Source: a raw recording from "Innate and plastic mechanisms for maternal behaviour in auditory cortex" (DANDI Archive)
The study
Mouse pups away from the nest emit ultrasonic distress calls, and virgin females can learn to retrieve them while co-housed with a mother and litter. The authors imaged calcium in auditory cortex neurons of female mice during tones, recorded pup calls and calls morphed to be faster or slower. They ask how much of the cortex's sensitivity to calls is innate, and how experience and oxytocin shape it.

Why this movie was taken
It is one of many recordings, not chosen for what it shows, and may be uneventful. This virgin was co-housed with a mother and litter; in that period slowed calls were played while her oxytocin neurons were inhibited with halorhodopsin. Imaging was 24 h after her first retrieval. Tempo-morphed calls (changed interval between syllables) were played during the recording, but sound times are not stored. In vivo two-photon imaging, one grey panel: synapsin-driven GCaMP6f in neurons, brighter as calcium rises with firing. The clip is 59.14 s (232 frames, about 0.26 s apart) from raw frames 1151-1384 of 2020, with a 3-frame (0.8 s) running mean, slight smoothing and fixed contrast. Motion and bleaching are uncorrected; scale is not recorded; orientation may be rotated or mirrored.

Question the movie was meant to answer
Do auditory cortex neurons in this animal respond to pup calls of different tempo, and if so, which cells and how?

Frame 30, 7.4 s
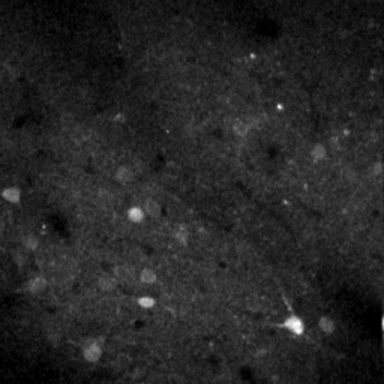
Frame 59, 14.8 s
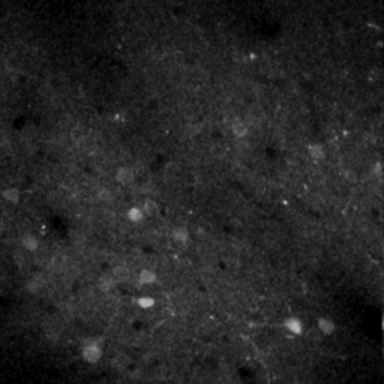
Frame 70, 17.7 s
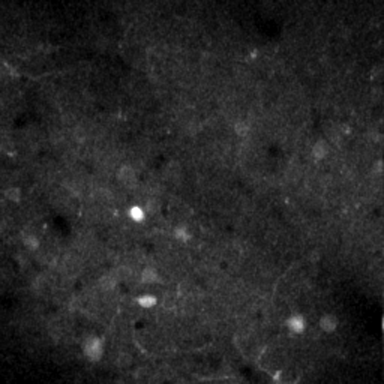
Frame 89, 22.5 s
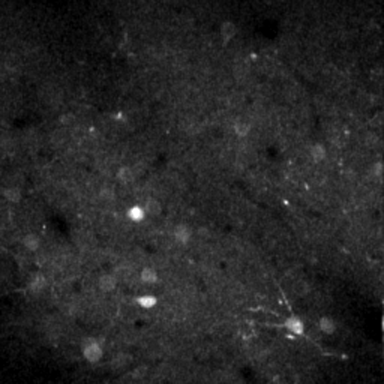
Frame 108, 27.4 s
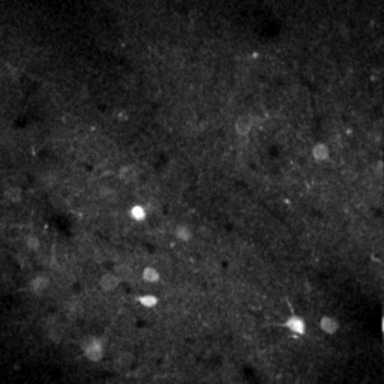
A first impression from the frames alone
A recurring arbor without a soma may be the apical tuft of a deeper pyramidal neuron. Seen: the same branches light near 2.5, 26.4, 44.8 and 50.6 s and are clearest at 45.1 and 50.4-50.7 s. They radiate from a punctum-sized hub, and no soma appears in any event. Inference: the hub could be an apical trunk crossing the plane, so this would be a deeper cell's tuft filled by a dendritic calcium spike or back-propagating spikes. Established knowledge: apical tufts can generate calcium spikes when top-down and sensory input coincide, so this could be an integration signal that soma-only analysis would miss. A soma just out of plane is the main alternative.

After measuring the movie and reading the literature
A "soma-less" arbor probably surrounds an out-of-focus cell body
Branches that flash together and seemed to have no cell body light up together with a faint, cell-body-sized glow beside them in all five events, so they most likely belong to an ordinary neuron slightly out of focus, although without a depth stack the branching tuft of a deeper cell is not excluded.

The test that would settle this, a depth stack showing a sharp cell body, cannot be run. What follows is the likelier of two readings.

The flashing arbor is real. Several branches in the upper right light together in the four episodes the first reader named, and a branch average finds a fifth, weak one at 11.8 s. The same masks at 287 other positions reached at most 3.8 against 6.3 here. By that measure the last three events are strong and the two early ones are marginal.

"No soma in any event" does not hold. In 5 of 5 events a soft round glow appears beside the bright punctum, as wide as in-focus cell bodies. It is not the neighbouring faint cell, which does not follow the branches. It persists when pixels near the punctum are excluded.

Timing supports a cell body. The glow peaks after the branches in 4 of 5 events, one of them disturbed by motion, about half a second later overall. One in-focus neuron behaves alike, its soma lagging its own dendrites, and slower somatic decay is known. Against this, there was no lag at 11.8 s or in the second recording.

One accidental focus change also supports it. At frames 179-181 the picture left its usual plane; a branch nearly vanished while the glow doubled. That rise was in the top 1.1% of field positions, but several other cells brightened too while five dimmed, so continued firing may contribute.

Geometry is undecided. Three of five branches meet at a node beside the punctum, as the first reader said; two do not. An apparent convergence of all five on the glow depended on which lines were kept, and I dropped it.

The three-frame averaging spreads events symmetrically, so it cannot create a lag, and neither it nor the smoothing (0.6 px) makes a body 13 px wide. The excerpt covers 234 of 2020 raw frames, so event counts describe this minute only. Only one of five other movies shows this field, and it repeats the arbor once, weakly.

My reading, about 75%, is proximal dendrites of one neuron slightly out of focus. Firing as the cause is inferred. A deeper cell's bifurcation or tuft is about 13%. Dendrites flashing with their soma are established (PMC6821494), and auditory-cortex dendrites have been imaged. The source paper could not be opened. Sound times are missing, so no link to pup calls can be tested. The finding is ordinary.

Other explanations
1. Apical bifurcation or tuft of a deeper pyramidal cell, punctum = trunk: about 13%. For: 3 of 5 branches meet at a node beside a bright punctum, a thick trunk or nexus just off plane could also blur and be slower, and the body is never in focus. Against: a soma-wide body in 5 of 5 events, offset from the punctum; many somata lie in this plane.
2. Branches of two or more co-active cells: about 9%. For: eastern and southern groups do not share a node; NE correlates weakly. Against: shared event times and both groups flank one body.
3. Haze only scattered light or neuropil around bright branches: about 3%. Against: it usually peaks later and stayed bright when the branches vanished.
4. Motion artefact: under 1%. Motion at frames 71-73 changed the haze by only about 6 units and showed no arbor.

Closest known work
Nearest: PMC6821494 (opened): L2/3 and L5 motor-cortex pyramidal cells imaged in 3D; most dendritic calcium transients coincide with global events of the soma or trunk. Same: whole-arbor co-activation. Differs: soma resolved, motor cortex, task.
PMC6974354 (opened): L5 visual-cortex tuft branches co-active (r 0.92), coupled to trunk and soma. Differs: tufts identified by reconstruction.
PMC9233502 (opened): basal and tuft dendrites of L2/3 cells in mouse auditory cortex, identified with z-stacks. Differs: anaesthesia, fear learning.
PMC6664352 (opened): review; slower somatic than dendritic decay, dendritic signals as readout of back-propagating spikes.
PMC11677229 (abstract only): tuft-wide calcium spikes in learning.
Left as new: nothing beyond one more example, in a pup-call recording without sound times.

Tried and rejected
Convergence of all five branch lines on the glow: placement jitter of 1.5 px leaves it nearer the glow than the punctum in 99% of draws, but leave-one-out and per-line distances show it is not robust, so it is no longer used as evidence. First in-plane soma/dendrite lag control used a background strip overlapping the soma and gave negative correlations; redone with data-driven dendrite pixels. Haze trace in a check used a wide background containing branches; a check preferred. Soma-scale regression maps peak on a branch and at the punctum (263, 116), so they do not separate glow from punctum. Stimulus alignment is impossible without sound times.

